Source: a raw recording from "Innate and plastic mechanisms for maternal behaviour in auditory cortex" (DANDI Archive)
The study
Mouse pups away from the nest emit ultrasonic distress calls, and virgin females can come to retrieve them while co-housed with a mother and litter. The authors imaged calcium in excitatory or inhibitory neurons of female auditory cortex during pure tones, pup calls and calls morphed in tempo, to ask how much call sensitivity is innate and how experience and oxytocin shape it.

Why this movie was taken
It is one of many recordings, made so that responses could be compared across animals and stages of co-housing. This female (C57BL/6) is pup-naive, before co-housing. Calls with changed inter-syllable intervals were played; the session label includes 71b, listed as a prototypical call (most common interval). Sound times are not stored. Single grey panel: in vivo two-photon imaging of a calcium indicator (type not recorded) in excitatory neurons; a cell brightens as calcium rises with firing. 230 frames at about 3.9 per second, 0 to 58.62 s, excerpted from raw frames 945-1178 of 2020. Running mean of 5 frames (1.3 s) and slight smoothing blur brief events; fine flicker is photon noise. Fixed contrast; no motion or bleaching correction, so the whole picture may shift. Scale not recorded; orientation may be rotated or mirrored. The excerpt was not chosen for its content and may be uneventful.

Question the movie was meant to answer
Does the brightness of excitatory cells change while morphed calls are being played to a pup-naive female, and if so in which cells, when and for how long?

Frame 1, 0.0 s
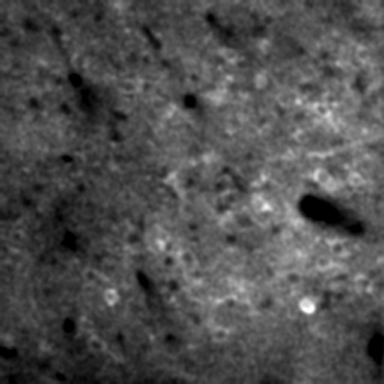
Excitatory neurons of the auditory cortex, probably pyramidal cells of the upper layers, sit here in a dense felt of their own dendrites and axons. Input from the thalamus and from neighbouring cortex drives them; when they spike, voltage-gated channels admit calcium, which binds the indicator and brightens the cell, then is pumped out more slowly than the spikes themselves. Local inhibitory neurons, not labelled here, normally keep firing sparse and brief. In other work, pup calls evoke weaker, more narrowly tuned responses in naive virgins than in mothers, so the test is whether any of these cells follow calls of altered tempo before maternal experience.

At this moment most cells look quiet: a few somata appear as faint rings, with indicator in the cytoplasm around a darker nucleus, barely above the neuropil. Blood vessels exclude the indicator and leave black gaps, the largest an obliquely cut vessel with a thin, bright neurite nearby. One compact, evenly filled soma is far brighter than the rest; it may be firing, or it may hold high resting calcium or excess indicator that has entered the nucleus. One frame cannot separate activity from expression, so this is the baseline for judging change.

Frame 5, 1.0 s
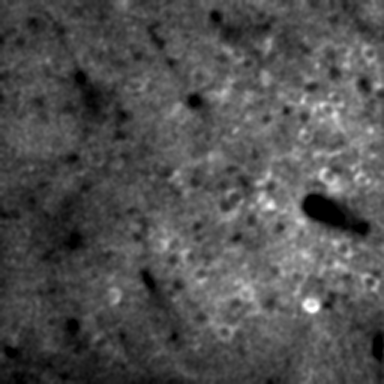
The cortex itself has moved under the objective, and that explains most of the change. Vessels and cells shift sideways together by roughly a third of a soma's width, and the focal plane now probably cuts a slightly different depth: the long neurite near the large vessel keeps its contrast, but many small rings with dark nuclei sharpen on the side of the field around and above that vessel. The blur in between is the running mean mixing the old and new positions, which also makes it hard to say how much of the sharpening is depth and how much is the tissue simply coming to rest. A postural movement, such as a limb or body shift, probably pushed the brain; nothing shows whether a sound provoked it.

The newly visible rings therefore cannot be read as neurons starting to fire, since cells gain and lose contrast according to where the plane cuts them. The brightest soma stays bright but now has a dimmer centre, which weakens my earlier suggestion of a filled nucleus; its even look may have come from an off-centre cut. Baselines should be reset from here.

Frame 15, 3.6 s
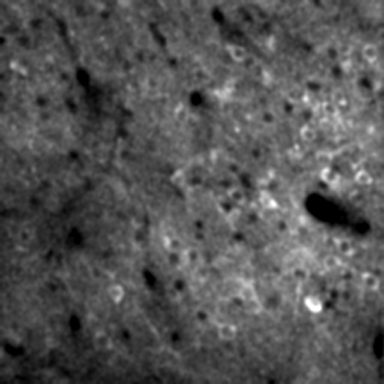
At the field edge, beyond the upper branching vessel, an excitatory neuron or touching pair is probably starting to fire. Its two-lobed body lies near background until about 2.6 s, then climbs to nearly 40% brighter by 3.6 s and is still rising, while the adjoining vessel and nearby dark profiles keep their shapes; a calcium rise explains that better than a cell drifting into focus. From 2.6 s the neuropil also brightens by about 3% over the whole field. Cortical neuropil pools signals from many axons and dendrites and can fluctuate coherently over at least 200 µm (PMC5519560), so shared input is possible, but a slow depth change could contribute.

The tissue is still settling with a small sideways drift, which explains cells that change outline rather than brightness: a short neurite in the crowded patch above the large vessel breaks into dots, a ring-shaped soma farther up sharpens, and thin processes emerge beside the lower vessel. The brightest soma loses its dim centre again, so its nuclear content remains unresolved. Without sound times, neither the firing cell nor the quiet of most others can be tied to a call.

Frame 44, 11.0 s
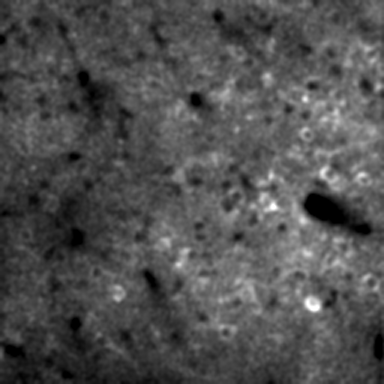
A few excitatory neurons fire, mostly one at a time. The two-lobed body at the far edge, which I saw starting, reaches about twice its resting brightness by 4.4 s, dips and partly recovers near 6 s, and is back near background by 7.5 s, although the plane then looks much as it did; that favours two closely spaced bursts and calcium clearance over lost focus. Around its first peak the neuropil brightens across the whole field by 3 to 4% and settles by 6 s, so this burst coincides with a diffuse, possibly shared rise.

A compact cell in mid-field then flashes, rising from 6.5 s to a peak near 7.5 s, about 50% above its usual level, and falling by 8.4 s while its neighbours and the nearby vessels stay put, which fits a short burst. At 8.2 s a ring near the upper vessel lights up for about a second, and a compact spot between the two lower vessels appears and persists, dimming by 11.0 s. The brightest soma's filled or hollow look still varies with the cut. Apart from the neuropil rise, activity is staggered; unknown sound times leave both spontaneous firing and call responses possible.

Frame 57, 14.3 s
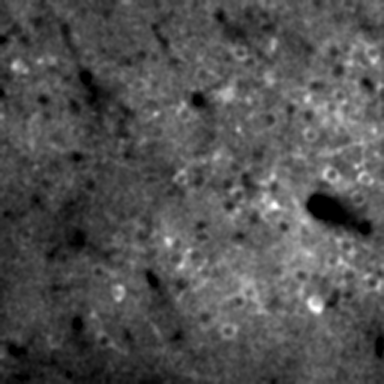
The two-lobed cell or pair at the field edge, beyond the upper branching vessel, fires again, more strongly than near 4 to 6 s. It is dim at 12.0 s, present by 12.8 s, strongest around 13.3 to 13.8 s and clearly dimmer at 14.3 s. It lights up in exactly the same place and with the same two lobes, while the neighbouring vessels barely change profile, so a repeated calcium rise explains it better than a cell drifting into focus. The rise to peak takes about a second, but the running mean stretches it, so the spikes behind it were probably briefer. The lobes could be two adjacent somata or a soma with its proximal dendrite.

Two fainter spots beside it emerge from about 13.8 s and brighten further as the pair is fading, perhaps separate processes or cells active just after it, although thin neurites and many rings elsewhere sharpen then too. The brightest soma shows its dim centre again at 13.3 to 13.8 s without losing brightness. With most cells unchanged, firing remains sparse; whether a call triggered this burst cannot be told.

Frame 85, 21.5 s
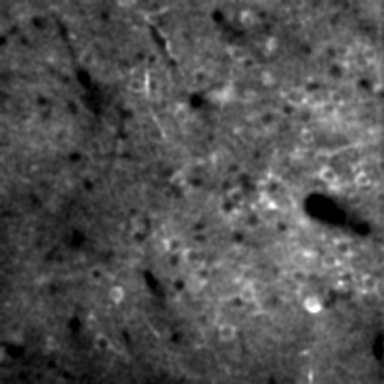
Excitatory firing stays sparse and staggered, and one cell sustains it. A ring-shaped soma beside the uppermost vessel emerges from about 16 s, is more than twice as bright by 18 s and is still high at 21.5 s, while a ring just below it hardly changes; that fits several seconds of repeated spiking better than focus. Other events are brief. The two-lobed body is back near background by 15.6 s. A cell at the upper edge is bright from about 15 s and gone by 17.9 s, and a fainter soma beside a small lower vessel follows nearly the same course. The two spots between the two-lobed body and its vessel brighten together for about a second near 18.7 s, and a compact mid-field spot rises from 19.7 s, peaks at 20.5 s and is gone by 21.5 s.

At 21.5 s several thin neurites stand out together, one hugging a small upper vessel, others in line below it, and another at the far lower edge. Calcium may have entered dendrites through back-propagating or local spikes, but the tissue is also shifting slightly. The brightest soma remains bright, and these cells do not fire as a group.

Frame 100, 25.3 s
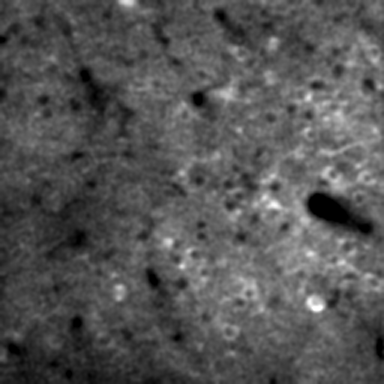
A set of thin neurites goes through what is probably a brief calcium event. The process along the small upper vessel, its fork near the edge and the longer process below brighten together from 21.5 to 22.3 s, stay bright at 22.8 s, are faint at 23.6 s and nearly gone by 24.1 s. The rest of the tissue holds almost still from 21.5 to 22.3 s while they brighten, so calcium entry now seems likelier than the depth change I rated equal, although a slight shift at that time may have helped bring them into the plane. They may be dendrites of one neuron, filled by back-propagating or local spikes. The far lower neurite and a few spots near the brightest soma rise with them but fade by 22.8 s, suggesting separate sources.

A soma at the upper edge brightens from about 22 s, peaks near 24 s and remains bright at 25.3 s. It could be their parent, since thin dendrites generally clear calcium faster than somata, but the connection is not resolved. Meanwhile the ring-shaped soma beside the uppermost vessel loses its signal between 23 and 25.3 s, ending an event of about 8 s. Most other cells stay unchanged.

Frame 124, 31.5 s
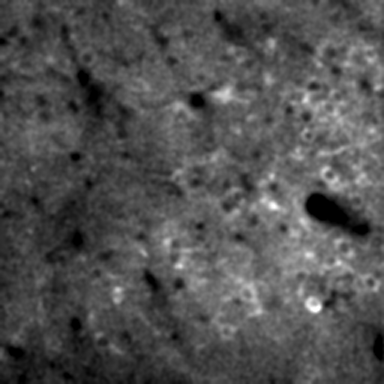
The upper-edge soma ends its burst. It is bright at 25.3 s, much dimmer at 26.4 s, and absent by 28.4 s. At 29.4 s the tissue sits much as it did at 25.3 s, with rings equally soft, yet the cell is still missing, so calcium clearance explains the loss better than movement. Counting from its rise near 22 s, the event lasted about 4 to 6 s, outlasting the neurites' signal; that fits a longer spike train but does not prove it was their parent.

A short process beside the lower vessel fires twice. It brightens at 26.4 s, peaks near 27 s and fades by 28 s, then stays dim through 30.2 s although nearby rings sharpen again; from 30.7 to 31.5 s it reappears at about half its earlier strength, even as those rings soften. A rise against the general loss of focus favours a second local calcium transient, in a dendrite, an axon or the edge of a small soma. The ring beside the large vessel softens at 29.4 s and recovers with many others, a sign of changing depth. The brightest soma alternates between filled and dim-centred in step, without lasting decay. No coordinated firing of cells appears.

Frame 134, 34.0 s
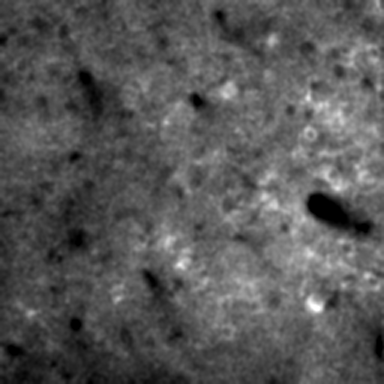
One excitatory neuron in the crowded patch above the large vessel now fires what is probably a short burst. Its ring of cytoplasm is barely distinct at 31.5 s, visible by 32.3 s and brightest at 32.8 to 33.3 s, with the nucleus still dark. Neighbouring rings, including the one beside the large vessel, hardly change during that rise, so calcium entry explains it better than a change of depth. A faint, compact spot beside the upper branching vessel is visible over the same second and gone by 34.0 s, perhaps a second cell or a process.

From 33.3 s the neuropil brightens across the whole field, reaching about 7% above its level at 32 s by 34.0 s. Such a diffuse rise could be calcium in many axons and dendrites at once, but the tissue moves in the same half-second: many rings soften together, one small ring sharpens, and the brightest soma looks filled again. Depth and shared activity therefore cannot be separated here, and the decay of the ring's burst cannot be timed. A spot emerging near the lower far edge is equally ambiguous. Most somata show no response of their own.

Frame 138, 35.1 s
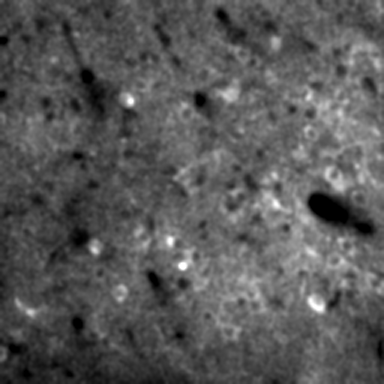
The whole field brightens and several excitatory neurons brighten with it, but the cortex is also shifting in depth, so a shared response remains only a possibility. The neuropil peaks near 34.8 s, about 9% above its level at 32 s and higher in every part of the field; pooled calcium in many axons and dendrites could do this, as could a plane passing through a brighter layer. A soma beside the upper vessel, barely distinguishable at 34.0 s, emerges by 34.6 s and becomes one of the brightest cells by 35.1 s. Another, next to a lower vessel, starts at 34.3 s and climbs over the same second. Meanwhile capillaries come into view, one running into the upper vessel, and dark nuclei sharpen across the tissue, as expected if the plane is crossing new cells.

The upper soma gains far more than most neighbours, so a burst added to the focus change is possible; a later fall with the vessels unchanged would support it. The spot near the lower far edge now proves to be part of a curved process, probably a neurite. Two compact spots beside the lower vessel tighten, more likely through focus. The brightest soma regains its dim centre, another sign of changing depth.

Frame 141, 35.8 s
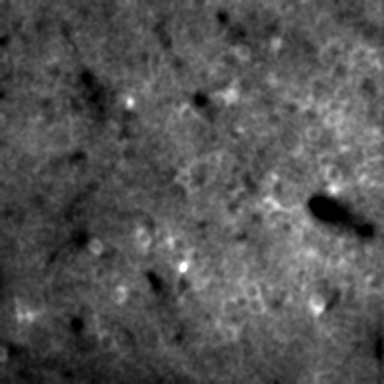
The plane is crossing the cortex at another depth again, so this interval shows anatomy more than firing. The field-wide brightening subsides, with the neuropil losing about 4% from 35.1 to 35.8 s; whether shared calcium is clearing or the plane has left a brighter layer cannot be told. The soma next to the lower vessel, which brightened over the last second, dims from 35.3 s into a ring around a dark nucleus. The soma beside the upper vessel narrows but stays bright. The capillary entering that vessel fades over the same half-second, so my test for a burst, a fall with the vessels unchanged, cannot be applied to either cell.

Losses and gains occur together, as expected from movement: one of the two compact spots near the lower vessel fades while the other persists, rings below the large vessel blur, and others farther from it sharpen. In the crowded patch, a thin process emerges reaching toward the large vessel, probably a dendrite coming into the plane. A spot against that vessel's wall also brightens by 35.8 s; calcium entry there remains possible. The usually brightest soma dims and becomes hollow, probably because the plane now cuts its nucleus. No population firing can be separated from the shift.

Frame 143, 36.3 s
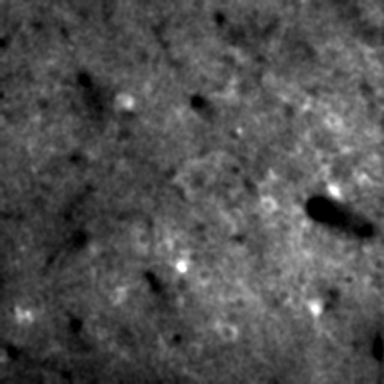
The cortex is still moving in depth, so the main change is which part of each neuron is sampled rather than how many are firing. In the crowded patch, the process reaching toward the large vessel fades by 36.1 s, and a ring of cytoplasm around a dark nucleus takes its place by 36.3 s. The process may therefore have been this soma's edge with a proximal dendrite. The soma beside the upper vessel broadens into a paler disc, while the ring next to the lower vessel almost disappears; with planes changing this much, neither supports a burst. The usually brightest soma looks filled again as its adjoining vessel changes profile.

The spot against the large vessel's wall is the best candidate for activity: it brightens at each step and lengthens along the wall while the vessel's outline changes little. Calcium entry is possible, but a neuron or process coming into focus would look similar. Fading rings elsewhere argue against a population-wide response.

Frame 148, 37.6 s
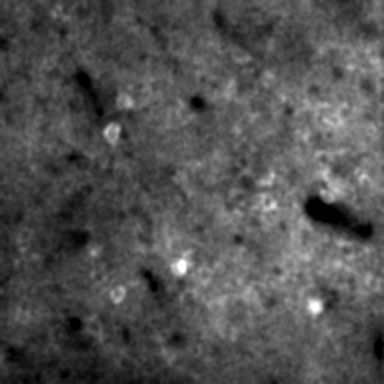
The plane is still moving through the cortex, and it now cuts across an excitatory neuron just beyond the end of the upper branching vessel. The soma is invisible at 36.9 s, faint at 37.1 s and by 37.4 s a crisp ring of cytoplasm around a dark nucleus, tapered at one end as if toward a dendrite. The vessel lengthens toward it over the same half-second, so a depth change probably exposed it. It outshines most rings, though, so a burst may add to the change; whether it fades while in focus would tell.

The compact spot near the lower vessel broadens and at about 36.6 s rivals the usually brightest soma, then eases slightly; it grew as the plane moved, so it is probably a bright cell body lying at this depth, though firing could add to it. The soma beside the upper vessel pales, the ring near the lower vessel sharpens, and two-lobed and ring-shaped cells near the lower edge fade, all as expected from moving depth. The spot on the large vessel's wall dims from 36.9 s into a paler, ring-like body as the vessel's outline indents, so it was probably part of a soma. No shared response stands out.

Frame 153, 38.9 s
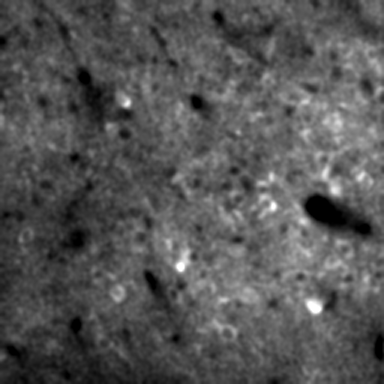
The cortex is probably moving back toward the depth it occupied around 35 s, and which neurons appear bright changes with it. The tapered soma beyond the upper branching vessel stays bright through 38.1 s, pales by 38.4 s and is almost gone by 38.9 s. The vessel shortens over the same interval and its entering capillary returns, so the plane has probably left this cell; its loss cannot be read as calcium clearance.

As the plane returns, the soma beside that vessel brightens again into a compact spot, a ring reappears near the lower edge, and the process reaching toward the large vessel comes back while that vessel's indented wall smooths out. Much of the upper soma's brightening at 35.1 s was therefore probably focus, making the burst I suggested less likely. The fastest change falls between 38.1 and 38.4 s, as after a body movement. The neuropil climbs by about 5% across the field at the same time. The view resembles that near 35 s, when the field was also bright, so a brighter layer could explain both rises; shared calcium in axons and dendrites remains possible, but no matching wave of firing somata is evident.

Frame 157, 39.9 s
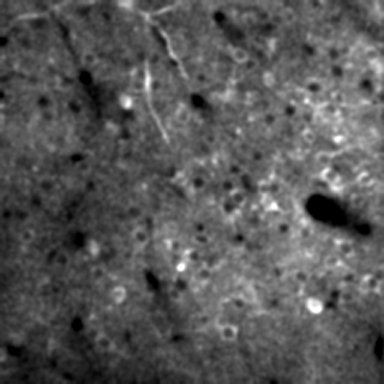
The neurites along the small upper vessel probably undergo a second calcium event. The process hugging that vessel, its fork at the edge and the longer process below are barely traceable at 39.4 s, clear by 39.7 s and brightest at 39.9 s, now joined by a thin process farther along the same edge. The upper-edge soma brightens with them. This repeated grouping strengthens my guess that soma and dendrites share a neuron, although co-active neighbours remain possible; back-propagating spikes would fill such branches within a fraction of a second.

The cortex also shifts in depth: capillary and neuronal profiles sharpen from 39.2 to 39.7 s, and in the crowded patch the process toward the large vessel again becomes a ring. A compact body in that patch gains about 40% over this second, from firing or from focus. The patch as a whole hardly changes from 39.7 to 39.9 s while the neurites keep brightening, which favours calcium entry, but focus may have contributed to their onset. The event falls on a field-wide neuropil rise that peaks near 39.4 s, about 2% above its level at 38.9 s; diffuse shared activity may accompany it, but most somata do not fire.

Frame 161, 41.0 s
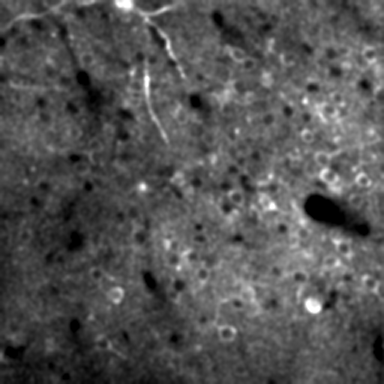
The neuron, or small group, behind the upper-edge neurites is still in its calcium event. The edge soma keeps brightening to 41.0 s, while the process along the small vessel, its fork and the longer process below are already strong by 40.2 to 40.4 s and then nearly level off. As in the event near 22 s, soma and neurites are active together, so a shared parent becomes more likely. A soma would lag if calcium builds up more slowly in its larger volume, but the running mean and the soma's position at the edge limit that reading.

A compact spot near mid-field brightens steadily from 40.2 s, in the same place as the one that flashed near 20 s, so it is probably the same cell or process firing again. Elsewhere the plane is still drifting. The soma beside the upper vessel fades from 40.2 s and is almost gone by 41.0 s, together with one soma and a compact spot near the lower vessels, while rings sharpen and a faint lateral process emerges; focus explains these losses better than clearance. The field-wide neuropil brightening subsides by about 4%, from 1 or more sources that this view cannot separate. No wave of firing somata appears.

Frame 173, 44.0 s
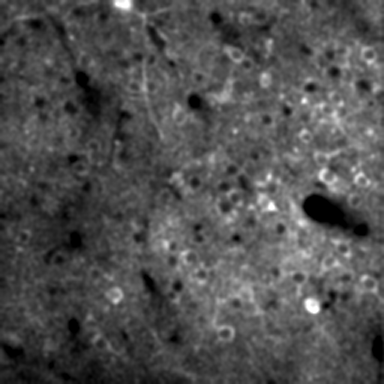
The upper-edge neurites end one calcium event and probably begin a weaker one. The process along the small vessel, its fork and the longer process below are strong at 41.0 s, faint by 41.5 s and nearly lost by 42.0 to 42.5 s, then return together at 43.0 s, strongest near 43.5 s and paling by 44.0 s. The surrounding vessels and rings barely change during the first fall, so fast clearance explains it better than focus. The edge soma stays bright throughout, as expected if a larger volume clears calcium slowly and a second burst tops it up. Repeated shared timing makes one parent neuron likelier, though a slight depth change around 43 s may have helped the branches reappear.

The compact mid-field spot holds until 42.0 s, dims at 42.5 s and is gone by 43.0 s, a plausible event of 2 to 3 s. A small spot beyond the upper vessel, visible at 41.5 to 42.0 s, is briefer still. Most cells remain unchanged, so activity stays sparse.

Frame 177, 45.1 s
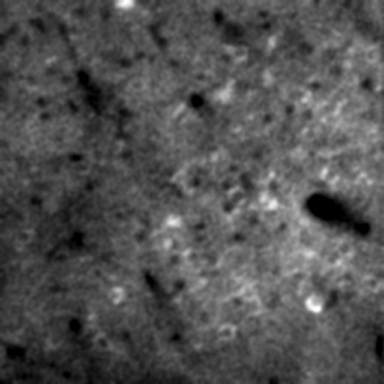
The cortex is moving again, so most excitatory neurons lose contrast here without evidence that their calcium fell. From 44.5 s rings of cytoplasm soften across the tissue, dark nuclei fill in and small capillaries fade together; the running mean blends the old and new positions, which adds to the smearing.

The upper-edge neurites probably finish their weaker calcium event just beforehand. The process along the small vessel and the longer one below are already much fainter at 44.3 s, while neighbouring rings are still crisp, then vanish as the plane shifts. The edge soma stays bright, again consistent with slower clearance in a cell body.

One compact body, just above the elongated lower vessel, gains brightness against the general loss: faint at 44.3 s, distinct by 44.5 s and bright through 45.1 s. It could be a neuron firing or one newly cut by the plane; a fall with stable surroundings would favour firing. The usually brightest soma becomes lopsided, as expected from a different cut. No population response is evident.

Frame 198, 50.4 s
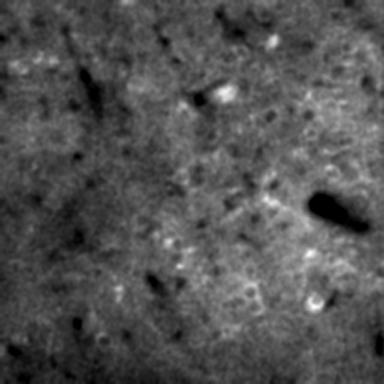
Calcium clears from the upper-edge soma once the cortex settles. From 46.1 to 47.6 s vessels and rings hold almost still, yet this cell dims steadily, then stays faint, so its firing has probably slowed or stopped. The compact body above the lower vessel is already gone at 46.1 s, but the plane changed as it vanished, so firing remains undecided.

Over the same quiet stretch several small elements are active. Two compact spots in the crowded region near the upper corner flash together from about 46 to 47 s and are gone by 47.6 s while neighbouring rings stay crisp, so they are probably linked cells or parts of one process. The short process beside the lower vessel, active earlier near 27 and 31 s, is bright from 45.8 to 48.1 s. A row of spots beside the upper elongated vessel emerges at 46.8 s, peaks near 48.6 s and fades by 50.4 s; its two brightest members are those that flashed near 14.5 and 18.7 s, so local calcium entry in a beaded process or small cells recurs there.

By 49.7 to 50.4 s the plane shifts again: rings soften and a capillary entering the rounder upper vessel returns. The broad soma beside that vessel brightens with it, so focus is the likelier cause. Most somata stay silent.

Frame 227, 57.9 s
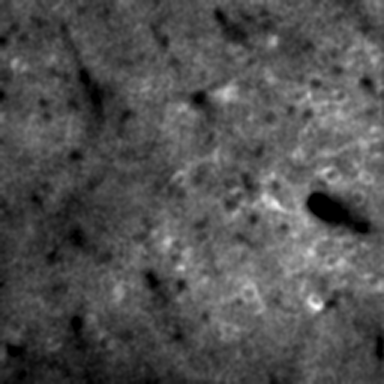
The two-lobed cell or pair at the field edge fires a third time. At 51.7 and 53.0 s it is near background; by 54.3 s both lobes are bright in the same place and shape as near 4 and 13.5 s, it peaks at 55.0 s and pales by 56.6 s while neighbouring rings stay crisp, so calcium clearing after a roughly 2 s event is plausible. The rise coincided with a depth change, but the cell's earlier bursts support firing. As it fades, the separate row of spots between it and the elongated vessel brightens again, peaking near 56.3 s, as it also followed the pair near 14 s. The neuropil rises by about 4% across the field from 53.0 to 54.5 s and then subsides, as near the first of these bursts, though here the tissue moved too.

The broad soma beside the rounder upper vessel pales at 51.7 s, brightens at 54.3 s as its capillary returns, and pales again, strengthening focus as the explanation. The ring beside the large vessel mostly follows its neighbours' sharpness. One compact spot near the lower vessel stands out at 55.3 and 56.6 s, perhaps firing; blurring by 57.9 s hides its decay. Without sound times, call sensitivity remains undecided.

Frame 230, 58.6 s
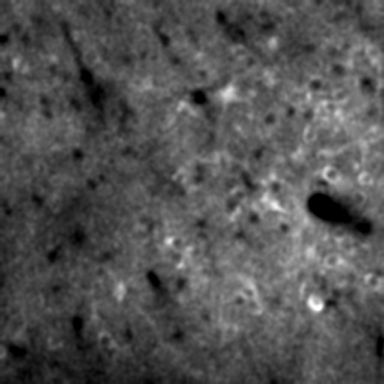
The cortex is settling after another shift in depth, so neurons regain contrast without evidence of new firing. From 58.1 to 58.6 s, rings of cytoplasm sharpen beside and below the large vessel, while small capillary profiles and dark nuclei become distinct together, as expected when the running mean stops blending two positions. Beside the rounder upper vessel, a faint patch resolves by 58.4 s into a bent process, probably a neurite or soma edge entering the plane, and the bright soma opposite tightens without a clear gain. A ring near the lower edge gives way to a curved process, again a different cut.

The compact spot above the lower vessel, probably the one I flagged as perhaps firing, tightens with its neighbours, so focus explains its recovery. The brightest soma fills in again; its core has sat at the display ceiling for nearly the whole minute, so its steadiness fits high resting calcium or heavy expression but could hide some modulation.

The excerpt ends with sparse candidate events, several of them repeats in the same cells, and a few slow field-wide neuropil rises that overlap with movement; without sound times, none can be tied to a call.

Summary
Excitatory neurons in auditory cortex integrate thalamic and local input; spiking admits calcium, which brightens soma and dendrites until it is cleared, while inhibition normally keeps firing sparse. Most somata here stay near baseline for the whole minute, but several elements fire repeatedly. A two-lobed cell or touching pair at the field edge fires at about 4 to 6, 13.5 and 55 s. An upper-edge soma and thin neurites, probably one neuron, brighten near 22 s, again from 39.7 to 41.5 s, and the neurites more weakly at 43 to 44 s; the neurites dim within 1 to 2 s, whereas the soma outlasts them. A mid-field spot fires near 20.5 and 41 s, a short process beside the lower vessel near 27, 31 and 47 s, and one ring-shaped soma stays elevated from about 17 to 24 s. Brief single events include a mid-field cell near 7.5 s and a ring in the crowded patch at 32 to 33 s. The neuropil also brightens field-wide, by 3 to 9%, peaking near 4.4, 34.8, 39.4 and 54.5 s. Body movement probably shifted the cortex repeatedly, notably near 1, 34 to 39, 45, 50, 54 and 58 s, so many other cells changed because the plane cut them differently.

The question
This movie answers partly. Some excitatory cells do brighten: the two-lobed cell three times for 2 to 3 s, the upper-edge soma for 4 to 6 s and later about 7 s, the mid-field spot for 1.5 to 2.5 s, and one ring for about 8 s. The frames at 41.0 and 42.3 s show the best case, because the surrounding tissue is nearly identical while the neurites fall from strong to faint. Frames at 35.8 and 58.6 s show cells changing mainly with depth. Somata did not fire as a population, but the neuropil rose across the whole field several times. The rise near 4.4 s comes with little motion; those near 34.8 and 39.4 s flank a large depth excursion, and that near 54.5 s accompanies a shift. Whether any event follows a morphed call is not answered: sound times are missing, so repeats cannot be aligned to stimuli.

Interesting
First, the upper-edge soma and neurites are active together three times, and the neurites clear faster. This could be one neuron whose spikes invade its dendrites, with thin branches extruding calcium quickly. I am fairly confident of the shared timing, less of the connection. Tracing the cell in a depth stack and imaging faster without averaging would test it.

Second, the neuropil rises across the field, and two of the two-lobed cell's three bursts coincide with such rises. Neuropil pools many axons and dendrites and is coherent over at least 200 µm in visual cortex (PMC5519560), so this could be shared input, from sound or arousal. Movement also shifts imaging depth by several micrometres in awake mice (PMC7318612). Another baseline recording of this mouse shows field-wide swings of 4 to 6%, at least one while its image holds steady, so motion need not explain them all. My confidence is moderate for the early rise and low for the others. Sound and running records with a calcium-insensitive co-label would separate these.

Third, one soma stays bright for the full minute, looking filled or dim-centred with depth. It may overexpress indicator or have chronically high calcium; sustained firing is less likely. Its core sits at the display ceiling, which could hide modulation, so confidence is low to moderate. The raw data, lifetime imaging or targeted recording would tell.

